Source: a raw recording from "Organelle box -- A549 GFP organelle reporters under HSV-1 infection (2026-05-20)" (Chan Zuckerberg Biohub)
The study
Live A549 human lung adenocarcinoma cells, each well carrying one GFP-tagged organelle marker, were filmed uninfected or with mCherry-tagged herpes simplex virus 1 (HSV-1) at MOI 3. The archive pairs organelle, label-free, nuclear and virus images.

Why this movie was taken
It is one of 14 fields of the infected EEA1 well (C4); well D4 is the uninfected control (9 fields). Nobody chose it for what it shows. Four panels of one field: top left, GFP-EEA1 (early endosomes), a maximum projection that may not span the cells' whole depth; top right, phase reconstructed from brightfield, one plane; bottom left, viral mCherry, which fills infected cells, one plane; bottom right, Hoechst (DNA), one plane. Spinning-disk confocal, 0.349 µm per pixel. Eight frames, at 0, 3, 6, 9, 12, 15, 18 and 21 h after virus addition; cells can move, divide or detach unseen between frames. Out-of-focus frames are black: the caption's "4" may be a count or a frame number. Contrast is fixed, gamma 0.7; bright parts can saturate. Bleaching, drift and focus are uncorrected. Fields may overlap and are not independent replicates.

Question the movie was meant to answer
What, if anything, changes in the EEA1 signal, cell shape, nuclei and viral mCherry over 21 h after virus addition, and does it differ from uninfected cells?

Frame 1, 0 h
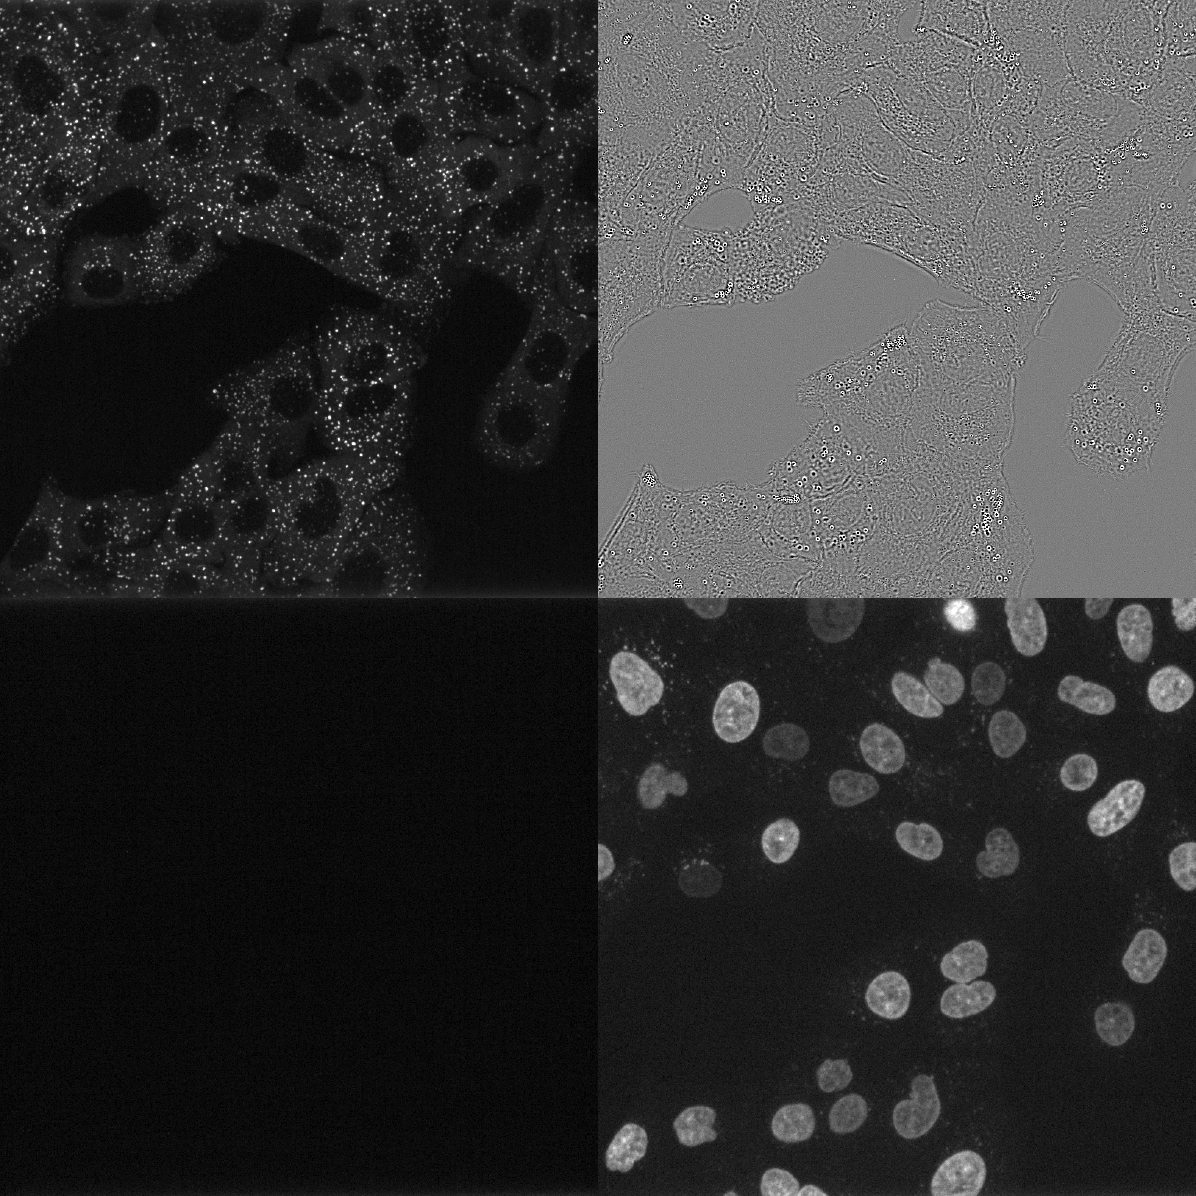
These A549 cells form a spread epithelial sheet that is still intact and shows no sign of infection. GFP-EEA1 reports early endosomes, the first sorting stations for internalised cargo. From other work, EEA1 binds Rab5 and the lipid PI3P on their membranes and tethers vesicles for fusion, cycling between membrane and cytosol. Here it marks many separate puncta scattered through the cytoplasm over a faint diffuse pool, probably unbound EEA1, and leaves the nuclei dark. Puncta density and brightness vary between cells, so each later cell needs comparing with its own starting state.

The cells lie flat, with thin, ragged margins facing cell-free gaps. Ring-like refractile bodies cluster in many of them, probably lipid droplets. Most nuclei are oval with textured chromatin; a few are lobed, and one cell in the lower group appears to hold two. One small nucleus is very bright, but its smooth outline and mottled chromatin make it more likely a compact interphase nucleus than a mitotic or dying one.

HSV-1 can enter by fusion at the plasma membrane or after endocytosis, then transcribes and replicates its DNA in the nucleus. Viral mCherry is undetectable, as expected before viral gene expression, though this cannot exclude virus already bound or entering. The experiment asks whether infection then reorganises endosomes, nuclei and cell shape; attributing changes to virus needs the uninfected well.

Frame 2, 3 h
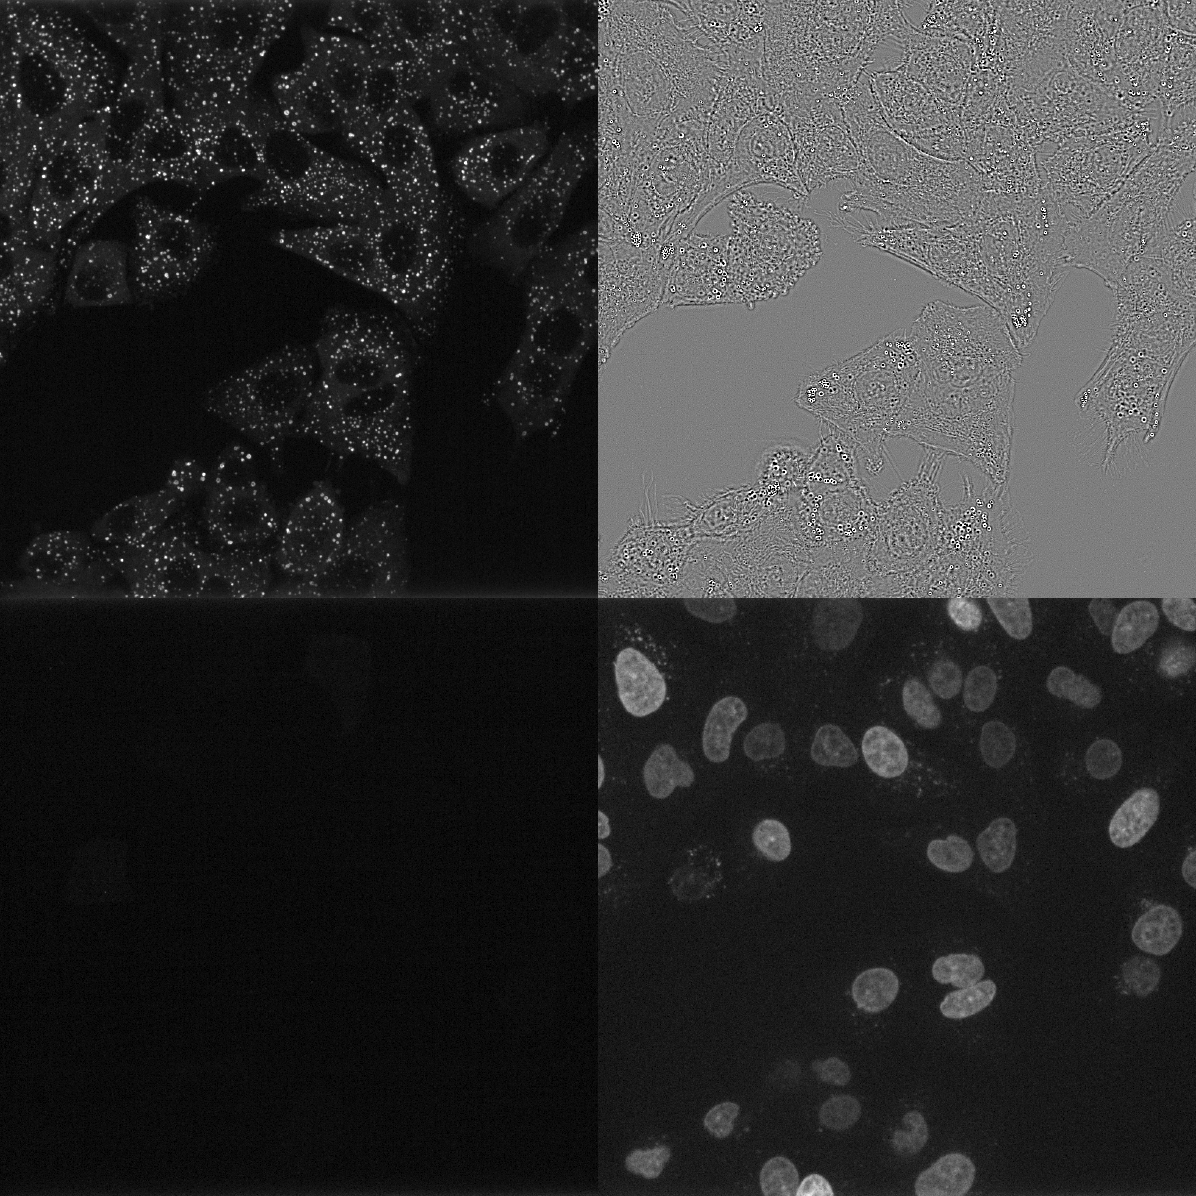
By 3 h, viral gene expression has begun in a few cells: faint mCherry fills one cell in the upper sheet and one at the edge of the cell-free gap. Two more are barely above background, one in the tongue of cells on the right and one compact lower cell. The upper cell keeps abundant EEA1 puncta. The gap-edge cell has few over a diffuse pool, but it already looked sparse at 0 h, so this is not evidence of viral disruption.

Cell shape changes much more widely. The lower group pulls away from the pair above, leaving thin strands that are probably retraction fibres still attached to the substrate. Margins sharpen into points, and some cells become compact and thicker. EEA1 puncta in several of these lower cells look fewer and larger, which could reflect endosome fusion or simple crowding as cells contract. Two retracting cells are among the trace positives, but most lack detectable mCherry. Uninfected fields show no such widespread retraction at 3 h, which makes an early effect of virus likelier than handling stress, though a difference between wells is not excluded.

Most nuclei keep their shape and chromatin texture. Hoechst is dimmer in nearly all of them, but it also falls in uninfected cells, so this is not a viral effect.

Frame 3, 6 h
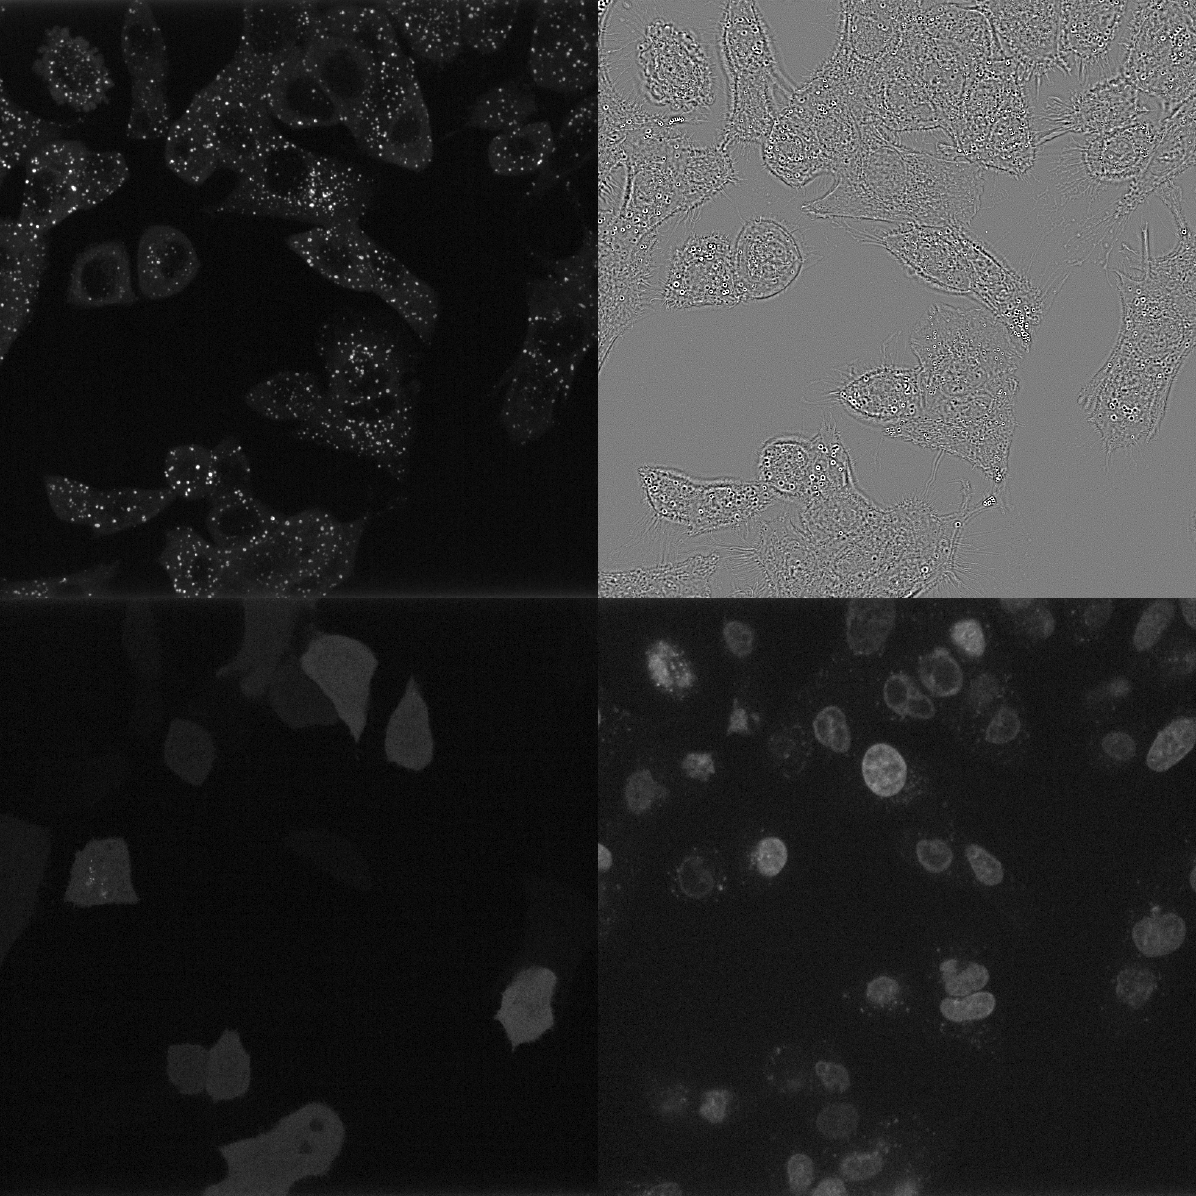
Viral gene expression has spread to about a dozen clearly positive cells, with several more at trace level. Such spread in onset is normal: in Vero cells infected with an mCherry-expressing HSV-1 at MOI 5, onset varied by more than 3 h (PMC5671993). All four cells with mCherry at 3 h have probably brightened strongly. Other lower cells that retracted before mCherry appeared are now positive, which strengthens early infection as a cause, though unlabelled cells retract too.

The sheet is breaking into islands as cells narrow or round up, and cell cover has dropped from about three quarters of the field to half; uninfected fields keep or gain cover. The upper-left cell, flat at 3 h, has rounded and is covered in membrane blebs before any mCherry is detectable. Several nuclei, including those of both clearest early positives, now show a Hoechst rim around a dim centre. This fits viral replication compartments pushing host chromatin outward, though one focal plane cannot prove it. Other nuclei look shrunken and irregular, some in cells with little mCherry.

EEA1 puncta are thinning, from 7.7 to about 5 per 100 µm² of cell, but not in step with mCherry. The bright right-hand cell has few puncta, though it started sparse, whereas the bright lower cell keeps plenty. The gap-edge cell's rounded neighbour lost about half its puncta without detectable mCherry. Endosomes may be losing EEA1, but rounding also changes what is sampled.

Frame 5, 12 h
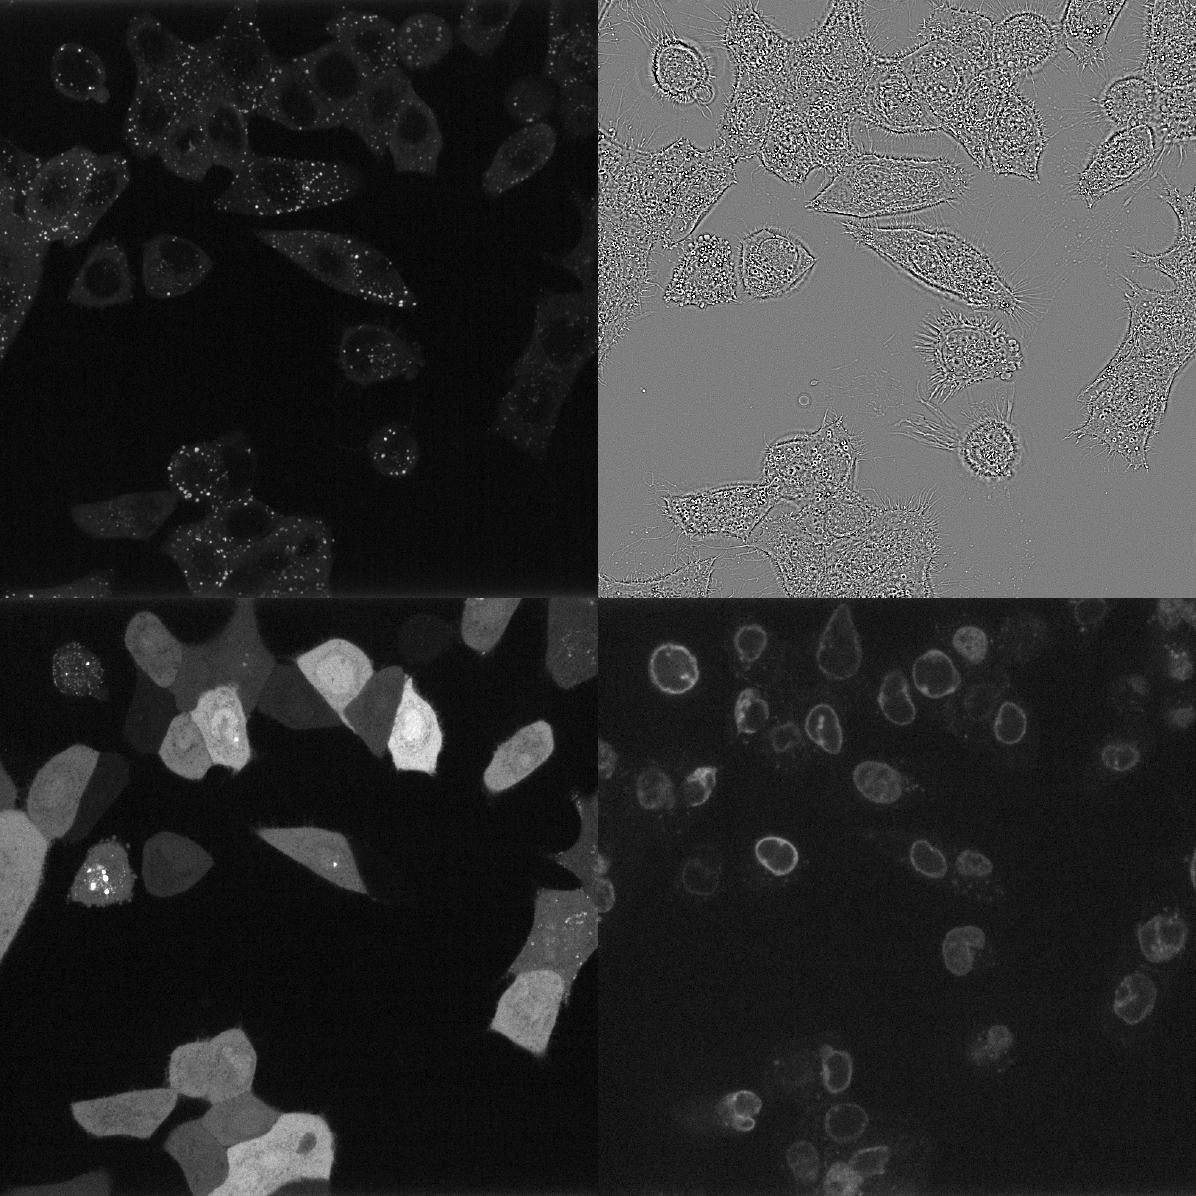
Infection now dominates the field: mCherry fills most cells, and the early positives have brightened strongly, so viral protein keeps accumulating. In the brightest cells mCherry is also enriched inside the nucleus. Hoechst rims around dim centres are common, while uninfected nuclei stay filled and textured. Live-cell work elsewhere found chromatin moving to the nuclear edge as replication compartments enlarge, between about 6 and 12 h (PMC6832731), which supports that reading. The gap-edge cell's neighbour, unlabelled at 6 h, is now positive with a sharp rim, so its earlier puncta loss may have reflected infection preceding detectable mCherry.

EEA1 puncta are fewer and dimmer in many positive cells, averaging 3.6 per 100 µm² against 7.6–9.1 in uninfected fields, where they have not declined. Bleaching alone therefore cannot explain the loss. The elongated lower-left cell lost most of its bright puncta as its mCherry rose, leaving a diffuse signal, while an mCherry-negative cell below the upper sheet keeps many. EEA1 may be leaving endosomes, perhaps through reduced PI3P or Rab5 activity. However, the field's diffuse pool has not risen overall and GFP per cell area has dropped, so falling EEA1 supply through viral host shutoff is also possible.

Two unlabelled cells have rounded, trailing retraction fibres and retaining large puncta; early infection or stress could explain them. Coarse mCherry clumps in the gap-edge cell, already present at 6 h, may be aggregates or lysosomal material. The upper-left round cell, mCherry-negative at 6 h, now holds granules over a weak diffuse signal and has a sharp rim.

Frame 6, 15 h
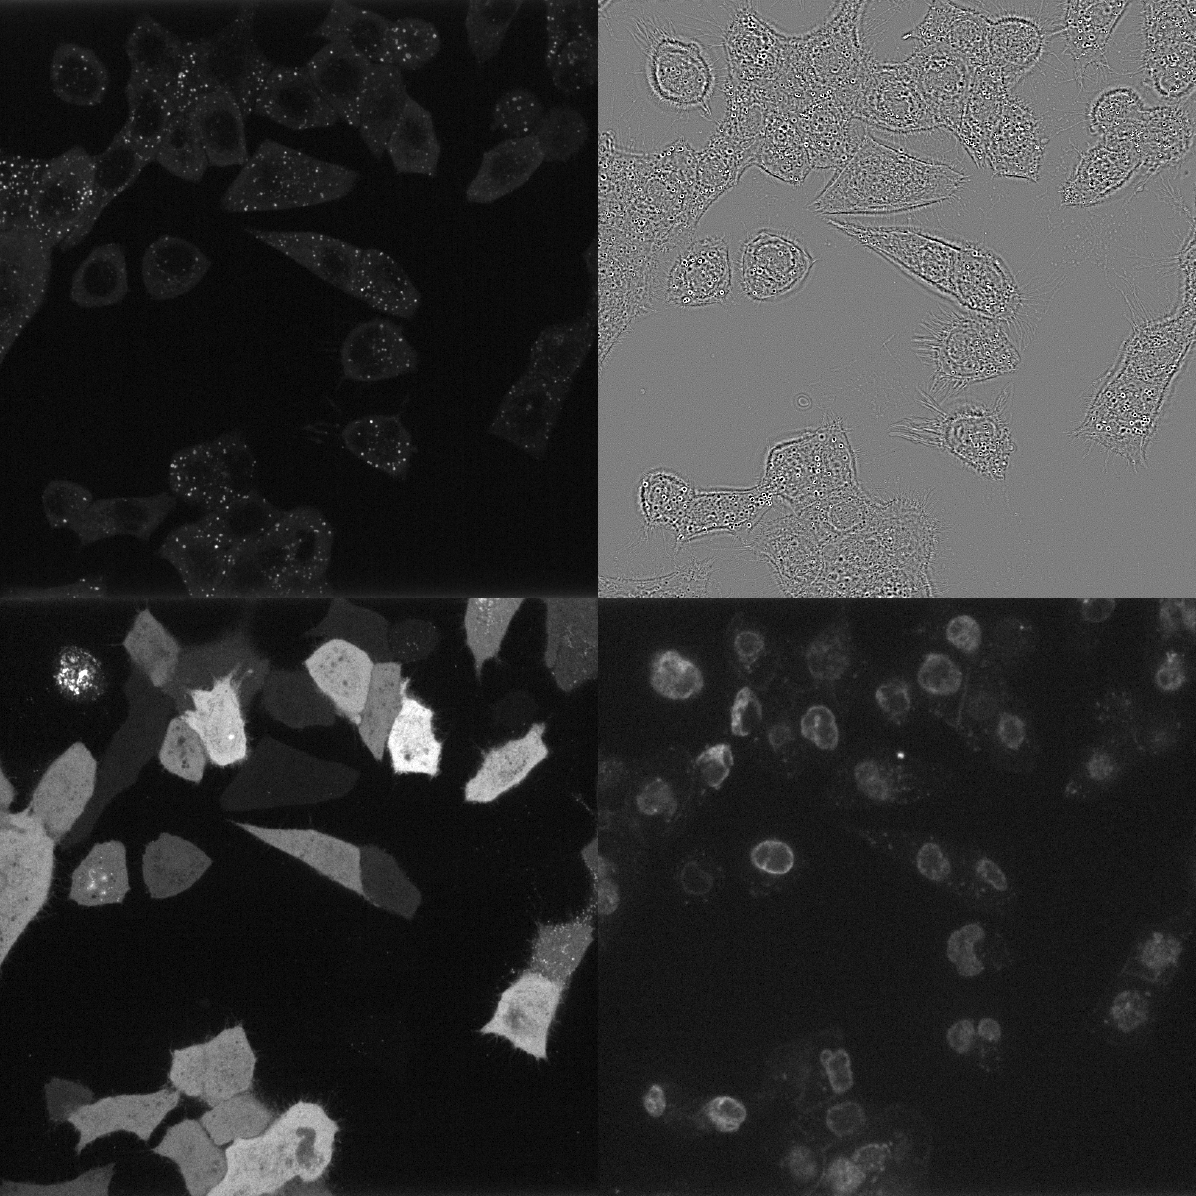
Infection keeps recruiting new cells while brightly positive cells endure. The cell below the upper sheet, the mCherry-negative comparison at 12 h, is now faintly positive, and the lower cell of the adjoining spindle-shaped pair, at trace level at 12 h, is clearly so. The spindle cell still holds its puncta, although dimmer. The cell below the sheet has already thinned from about 7 to 5 puncta per 100 µm², with the rest dimmer, so endosome loss is gradual and begins around the time mCherry becomes detectable. Strongly positive lower cells also keep puncta, and one round upper-right cell that looked diffuse now shows them, so changing cell height and sampling still matter for single cells.

The two retracted cells now show an mCherry haze barely above background. The lower one has partly respread and shows two small nuclear profiles. One of two neighbouring cells here already appeared binucleate from 0 to 6 h, so binucleation or a lobed nucleus is at least as likely as recent division.

The upper-left round cell gains bright mCherry granules and its EEA1 puncta dim; it may have concentrated viral protein or engulfed debris. Small mCherry specks also start to collect in the cell-free gaps, about four times denser than at 12 h, and may be released virus or cell debris. Dark mCherry-excluding spots in many cells are probably droplets or vacuoles. Hoechst rims look less sharp, but a focal shift could cause that.

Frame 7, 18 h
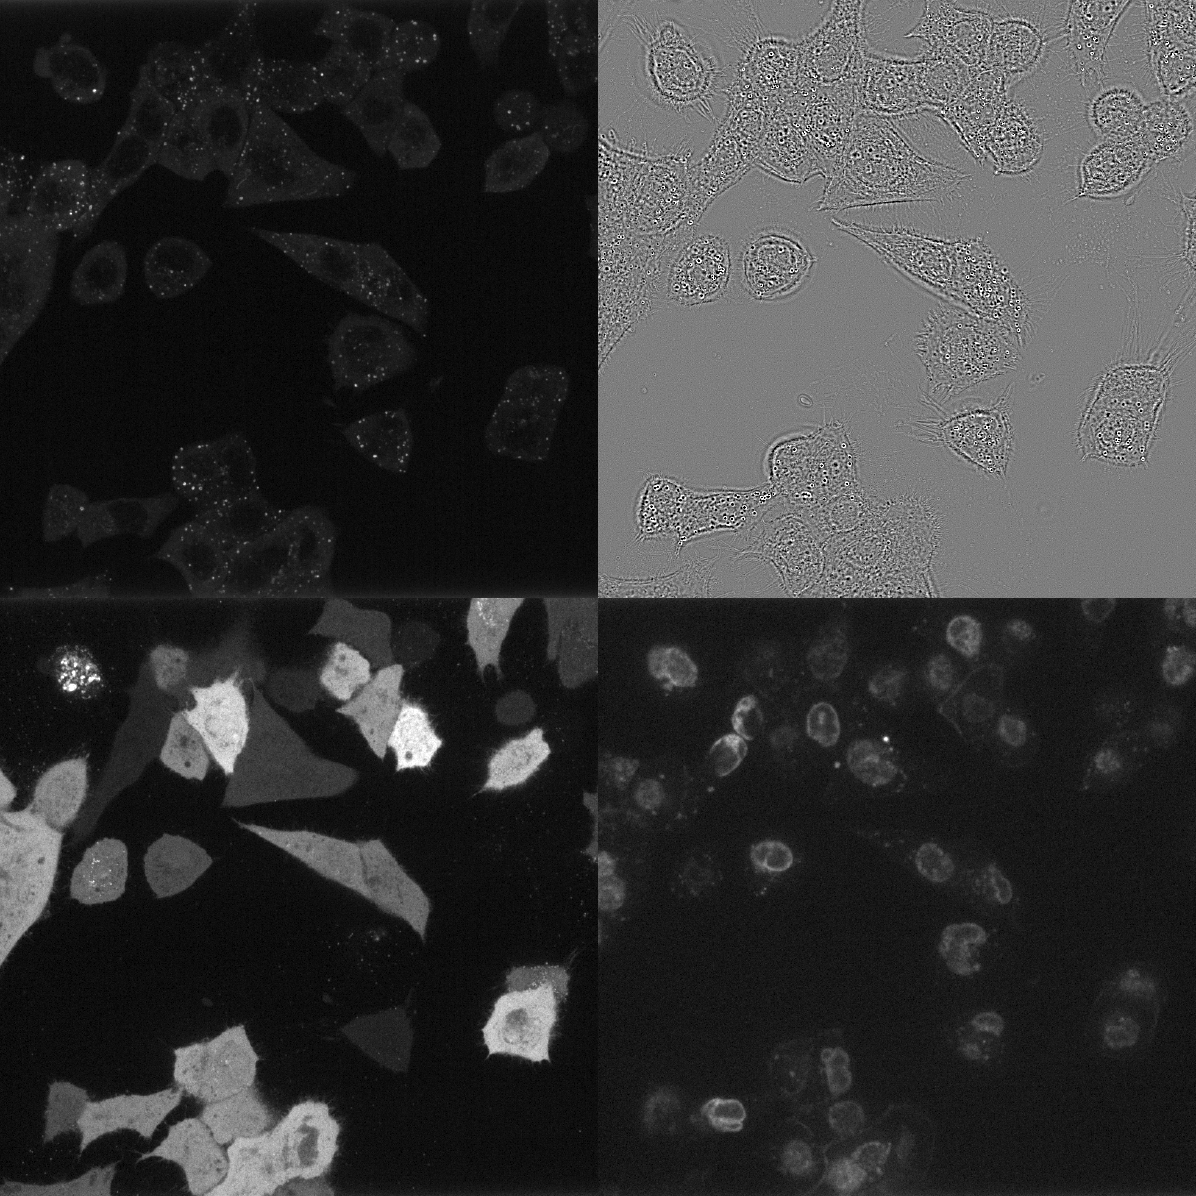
Late-expressing cells are now catching up. The lower cell of the spindle-shaped pair, faint at 15 h, nearly matches its partner, so viral protein accumulates quickly once expression starts. The lower retracted cell, barely above background at 15 h, turns clearly though weakly positive, and a round upper-right cell brightens too. These may be secondary infections or slow-starting primary ones. The cell just above the lower one shows mCherry specks over at most a trace of diffuse signal, perhaps internalised virus or debris. Specks in the cell-free gaps have about doubled in density, so such material is available outside the cells.

Shape changes diverge. The granular right-hand cell retracts onto its brighter neighbour, leaving long fibres, and a bright upper-sheet cell contracts. Yet the cell below the upper sheet spreads, and a lower-left rounded cell flattens as its mCherry rises, so infection does not drive one-way rounding.

The cell below the sheet loses more EEA1 signal: its puncta fall to about 4 per 100 µm² and dim further as its mCherry triples. This fits endosomes losing EEA1 as viral expression rises. The speckled cell's puncta hold fairly steady, and uninfected cells keep bright puncta at this hour, so bleaching is an unlikely explanation. Hoechst rims persist in several nuclei.

